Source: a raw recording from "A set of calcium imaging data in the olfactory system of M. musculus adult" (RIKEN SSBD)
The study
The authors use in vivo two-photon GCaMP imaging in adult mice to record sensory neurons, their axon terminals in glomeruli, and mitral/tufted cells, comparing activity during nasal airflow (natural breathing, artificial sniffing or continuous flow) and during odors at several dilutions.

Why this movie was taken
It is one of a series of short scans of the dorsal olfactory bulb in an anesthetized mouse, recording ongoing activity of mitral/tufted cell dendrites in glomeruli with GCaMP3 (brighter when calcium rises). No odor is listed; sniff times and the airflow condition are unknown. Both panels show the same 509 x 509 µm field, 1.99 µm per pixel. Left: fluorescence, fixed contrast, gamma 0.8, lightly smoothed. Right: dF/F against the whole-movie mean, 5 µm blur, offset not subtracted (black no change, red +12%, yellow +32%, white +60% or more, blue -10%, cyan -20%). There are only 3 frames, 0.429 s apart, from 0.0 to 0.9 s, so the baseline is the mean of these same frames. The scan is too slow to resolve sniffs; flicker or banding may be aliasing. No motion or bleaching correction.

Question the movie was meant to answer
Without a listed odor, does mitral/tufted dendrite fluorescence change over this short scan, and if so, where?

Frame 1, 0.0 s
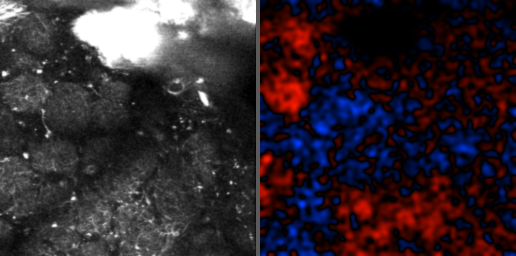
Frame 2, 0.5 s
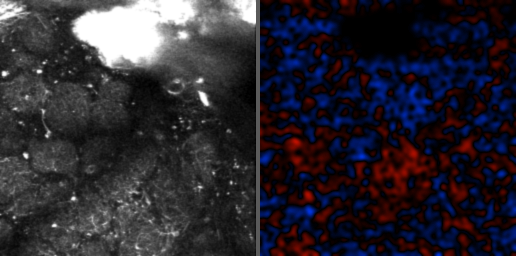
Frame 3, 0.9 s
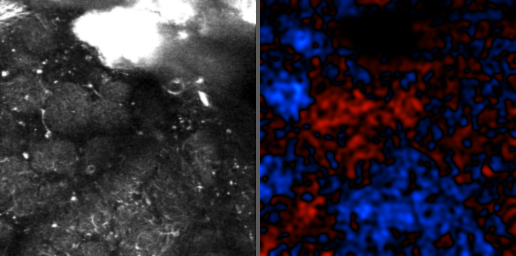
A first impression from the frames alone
The zone of raised calcium shifts row by row: fibrous neuropil first, then the dim area, then the pale pair, as a shared rhythm read by a slow raster would. Seen: the raised zone lies in the fibrous neuropil at 0.0 s, in the dim area and rounded glomerulus next to it at 0.5 s, and in the lagging glomerulus and pale pair at 0.9 s. By eye this is about 80-110 µm per frame. The notes treat the bands as weak and do not use their direction. Inference: if lines run from the bright mass toward the fibrous neuropil and fill the frame time, a common 2.7-2.8 Hz dendritic rhythm (the rate noted in faster scans of this series) gives about 1.16-1.20 cycles per frame. Points of equal phase should then move backward through the rows by about 14-17% of the field, or roughly 70-85 µm per frame. Direction and approximate size fit, so the raster itself may carry timing information about breathing-paced input. A real wave of excitation, or slow activity in separate glomeruli, could look the same.

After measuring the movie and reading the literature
Slow scanning may make a calcium rhythm seem to move
In a mouse smell centre, a bright zone seems to drift about 90 to 125 µm between slow picture frames, and the likeliest but unproven reason is that spots pulsing about 2.8 times a second are read line by line from top to bottom; three frames cannot rule out slow activity in separate spots.

The tests that would decide this (a reversed or rotated scan, a breathing trace, a second full field) are not available, and the strictest test run, surrogate fields with the same patch sizes, is not passed (p=0.18 and 0.066). The cause below is therefore inferred.

What is seen, in one movie of three frames: fibrous dendritic neuropil is about 5% above its mean at 0.0 s, the dim edge and a round glomerulus 3-5% up at 0.5 s, the pale pair 5-6% up at 0.9 s. Row profiles shift up by 44-63 rows, or 88-125 µm, in both steps; the centroid gives 50 and 85 µm. Tissue displacement is at most about 0.1 px.

The fast strips supply missing facts. In 3 of 3 there is a rhythm at 2.75-2.81 Hz, near the published breathing rate of anesthetized mice (about 2.4 Hz); no breathing was recorded, so that link is untested. Phase advances down the rows in 24 of 28 responsive blocks, by 1.1-2.1 degrees per row pooled against 1.6 expected. Slow frequencies show no such advance in two strips; the third is too incoherent to judge. A shared pulse would then seem to move 41-46 rows up per full frame.

Correcting the main movie for row time raises coherence of 15 regions from 0.17 to 0.47, reverse 0.14. But only 8 of 15 regions then agree within 45 degrees, against 5 uncorrected; the left glomerulus and the dim glomerulus stay about 105 degrees away. Shuffling regions gives p=0.053, and 0.007 only after a post hoc exclusion. The best slope is 2.3, not 1.6 degrees per row, and both steps fall in the observed range in 13% of surrogates. Simulations favour rhythm plus slow activity over slow activity alone by only 2.5 to 7 times.

Processing: dF/F against the mean of three frames forces each pixel to sum to zero, so every rise has a matching fall and smooth patches can appear to swap or shift; the surrogates keep this property. I used the gray panel with gamma undone, not the colors, and left the saturated mass out. Light smoothing cannot add a direction. Raster sampling is itself the proposed cause.

I give 0.55 to an undersampled rhythm skewed by the raster, 0.3 to slow glomerular activity alone, and little to a wave or optical pulsation. The nearest paper opened, PMC7378796, already shows sniff-locked phases; only the row-timing reading is left, and it is unproven. The source paper was not read.

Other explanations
1. Slow (<1.8 Hz) activity in separate glomeruli, sampled normally: about 0.3. For: most regions simply rise or fall over three frames; slow variance equals or exceeds the rhythm in 2 of 3 strips; surrogates are not beaten. Against: fields built from slow-only strip traces reached the observed directional gain in 3% of draws (24% for full traces), had the top-to-bottom correction best in 15% (60%), and reached R 0.47 in 28% (68%): factors of about 2.5 to 7. Share of variance in the linear component (85%; pure rhythm 88%) does not discriminate.

2. Real travelling excitation: about 0.05. For: smooth order over tissue. Against: opposite change in the same rows at left; size and direction match the raster. Not excluded without a rotated scan.

3. Breathing-locked vertical motion or optical pulsation: about 0.07. For: dark patch and some bright structures change; brightest strip pixels carry 2.4-3.6% rhythm. Against: lateral motion at the rhythm only 0.005-0.029 px; phase differs between glomeruli. Vertical motion is untested.

4. Noise or illumination banding: about 0.03. A -1 to -2% row band exists in frame 2; the main changes are 5% or more.

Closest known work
Nearest: PMC7378796 (opened): two-photon and patch recordings of baseline sniff-locking with varied preferred phase in anesthetized and awake mouse bulb; anesthetized interval 411.6 ms (about 2.4 Hz). Same: ongoing rhythm at a breathing-like rate with cell-dependent phase. Differs: resonant scanning, flow sensor. Left as new: only the row-timing reading of a slow full-field scan, which is unproven here.
PMC3610170 (opened): respiration modulates mitral/tufted GCaMP2 signal at 4-8 Hz frames; no row timing.
PMC6597857 (opened): inhalation-linked latency diversity at 15.5 Hz with artificial inhalation.
PMC10942589 (opened): sequentially active modules can look like a travelling wave under limited sampling; different system, not raster delay.
PMC3554663 (opened): islet calcium waves; nothing on row delay in the passages read.
That raster rows are acquired at different times is established knowledge; searches 10, 18, 22, 23 and 25 found no paper using it for respiration phase in the bulb.

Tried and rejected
Matching strips to the full field: no convincing match (r 0.34-0.56), so the same glomeruli were not compared. Slope inside regions of the main movie: positive in 8 of 11, but -1.3 to +2.6 and one ill-defined at -10.7; suggestive only. Row-lag phase overshoots at 64 rows (152 deg, predicted 102) and coherence is low, 0.08-0.32. Frequency fit: broad, 2.4-3.3 Hz. Surrogates: not significant. One exact common phase: rejected, since strip 60 shows repeatable offsets spanning about 70-80 deg (half-to-half r 0.95) and 7 of 15 main-movie regions do not fit.

